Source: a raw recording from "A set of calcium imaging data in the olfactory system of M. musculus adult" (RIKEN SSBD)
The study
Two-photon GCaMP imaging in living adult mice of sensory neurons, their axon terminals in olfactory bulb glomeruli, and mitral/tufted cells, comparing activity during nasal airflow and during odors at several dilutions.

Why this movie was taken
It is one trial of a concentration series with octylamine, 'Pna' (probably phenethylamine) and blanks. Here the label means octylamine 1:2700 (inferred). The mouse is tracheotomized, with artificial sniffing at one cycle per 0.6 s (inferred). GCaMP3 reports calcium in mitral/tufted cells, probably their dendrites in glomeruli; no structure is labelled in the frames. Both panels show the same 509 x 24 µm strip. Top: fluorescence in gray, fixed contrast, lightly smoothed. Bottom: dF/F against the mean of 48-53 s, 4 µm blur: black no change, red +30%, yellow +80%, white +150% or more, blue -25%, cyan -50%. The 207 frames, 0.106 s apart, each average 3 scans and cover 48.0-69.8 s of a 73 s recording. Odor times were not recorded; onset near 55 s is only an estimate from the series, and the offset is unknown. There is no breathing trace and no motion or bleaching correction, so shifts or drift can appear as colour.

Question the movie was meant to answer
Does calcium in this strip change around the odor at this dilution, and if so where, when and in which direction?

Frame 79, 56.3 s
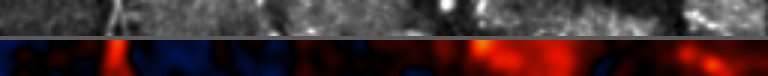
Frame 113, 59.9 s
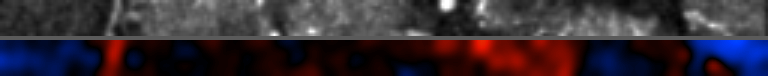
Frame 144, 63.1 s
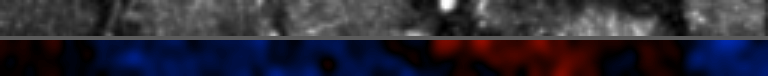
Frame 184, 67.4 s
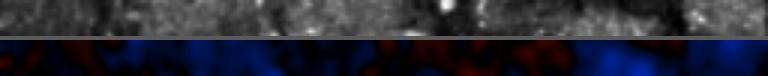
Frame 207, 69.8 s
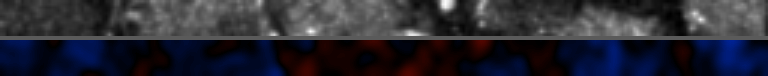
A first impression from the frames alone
One strong, patch-wide calcium pulse just as the odor response switches off. Seen: this patch gains about 26% on average for roughly 0.3 s at 61.3-61.6 s, more than twice its usual sniff pulse. The pulse fills the patch and stops at the next border, where the neighbouring middle patch is falling below baseline. Within a second it is below baseline too, while both thin processes lose their gain. The earlier notes report that this patch is strongly active throughout 56-62 s in a no-odor trial and also pulses near 61.5 s in two 'Pna' trials. Known: a few percent of glomerular regions respond at odor offset (PMC3578271). Inference: its tufts may be driven by carrier flow or a contaminant, held down by odor-evoked inhibition, and released for one sniff when the odor leaves before the flow stops. A true OFF response is the main alternative.

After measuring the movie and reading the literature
One glomerulus flares on the first odor-free sniff
In a mouse smell-center recording, one patch gives a single sniff-long calcium burst just as the odor leaves; it is the patch's largest event in 3 of 4 odor trials, weak in the fourth, and missing from the only no-odor trial, where the same patch is instead active throughout.

What cannot be tested comes first. There are no valve times, only one blank, one trial per odor dilution opened and one mouse. The pulse is seen; its cause is inferred.

The pulse itself is sound. The patch just right of the dim end rises from 0% to 28% at 61.1-61.3 s and is nearly gone by 61.8 s, 2.5 times its usual sniff response. Every part of the patch takes part, and its right-hand neighbour does not. It persists in raw gray with four different baselines, and averaging of scans is far too mild to make it. A motion check that recovers imposed shifts to within 0.5 px finds no displacement big enough.

It repeats as the largest event of its trial in 3 of 4 odor trials: this one and both 'Pna' trials (62% and 51%). In octylamine 1:300 it is weak (13%) and smaller than that trial's own early peak (15%). The one blank shows no jump.

The blank offers a lead. Without odor the patch responds from 56.1 s (39%), falls to 18% and is still active at 62.3 s. All four odor trials are quieter (-1% to 10%, against 15.5%). Octylamine-driven patches start near 55.1-55.2 s and begin to fade near 61 s, so the blank-like drive appears to lag the odor and outlast it. The pulse falls in that gap and resembles the blank response in shape (r 0.66-0.90). Release from odor-linked suppression is therefore the best single account, at about 0.4.

Several measurements go against it. Only the two Pna pulses exceed everything in the blank, which needs extra gain such as unadapted input or rebound. Pulse size does not grow with suppression; the correlation with odor-period level is positive (0.96, n = 4). The patch is low only relative to a single blank, which is file 1; if files are in recording order, a first-trial effect could explain it, and pulse size also roughly follows file number. Another patch, P4, is suppressed and then clearly overshoots in only 1 of 4 odor trials, modestly in one more. Rebound, wash-out through a stimulating concentration, and a valve transient remain open.

The nearest paper opened, PMC3578271, already reports OFF responses in 2% of responding glomerular regions and rebound after inhibition; mitral off-responses are also known (PMC4219419). What is left as new is narrow: in one patch, the offset burst belongs to a region strongly driven in the blank. The likely source paper could not be read and may plot these traces. Repeated, interleaved blanks with odor and carrier durations varied separately would decide.

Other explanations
1. True OFF response or post-inhibitory rebound in the bulb. For: Pna pulses exceed any blank response; 4 of 7 odor-inhibited juxtaglomerular neurons rebounded after the odor (PMC3578271). Against: P1 was not clearly below its pre-odor level, and the pulse is not larger where suppression is deeper. Probability about 0.25; can coexist with release.

2. Wash-out through a low concentration that excites P1. For: the weaker octylamine gives the larger pulse, and the blank (perhaps trace odor) excites strongly. Against: no pulse as the odor arrives (P1 averages -0.05 to -0.08 at 55.15-55.85 s in the 4 odor trials); the 9-fold Pna change leaves size and time similar. Probability about 0.2.

3. Valve or flow transient at closing. For: P1 may be flow-sensitive, and all 5 trials show a small dip at 55.2-55.8 s consistent with a switch. Against: no extra pulse in the one blank; pulse times vary 61.23-61.55 s, each 0.53-0.64 s after the previous P1 peak, although a flow transient read out at the next sniff would vary likewise. Undecided if the blank did not switch the same valve or if P1 was adapted. Probability about 0.15.

4. Motion, averaging, baseline, noise or display artefact. Rejected for the pulse itself.

5. Light spread from P1 could explain the weaker pulse in the adjacent dim region in the Pna trials; not separable here.

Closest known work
Nearest: PMC3578271 (opened). OFF responses in 3% of responding juxtaglomerular cells and 2% of 91 responding glomerular regions, tested by changing odor duration; 4 of 7 inhibited cells fired beyond baseline after the odor. Same: a transient at odor offset at glomerular scale. Differs: bulk-loaded dye, free breathing, no link to a blank response. Left as new, in one patch of one mouse: the patch that bursts at offset is one strongly driven in the blank.

PMC4219419 (opened): mitral cells occasionally show off-responses; none in almost 1000 external tufted cell-odor pairs. Differs: cell bodies, no blank-driven region.

PMC8059884 (opened): suppressed mitral/tufted calcium is nearly always matched by reduced glutamate input. No offset burst in the passages read.

PMC7335155 (opened): odors antagonise one another in sensory neurons, a possible cause of suppression. Differs: mixtures; no offset burst in the passages read.

PMC13116878 (opened): airflow drives some glomeruli. Differs: basal activity.

PMC11908152 (opened): non-monotonic glomeruli, relevant to wash-out; no match for offset terms.

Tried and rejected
Motion, with imposed-shift controls; the first shift check lacked a control, and one attempt at a control failed with a code error (end of). Averaging and baseline choice. Repeated frames and saturation. A multi-patch event: P2 does not pulse. Predicting pulse phase from the pre-odor rhythm missed by about 0.1-0.3 s in some trials, so strict sniff-locking is supported only by the interval from the previous peak. Another trial could not be opened. Searches 13, 15, 23 and 27 found no paper linking odor-offset bursts to a blank or airflow response. Odor names are inferred; 'Oca' and 'Pna' could be other compounds.

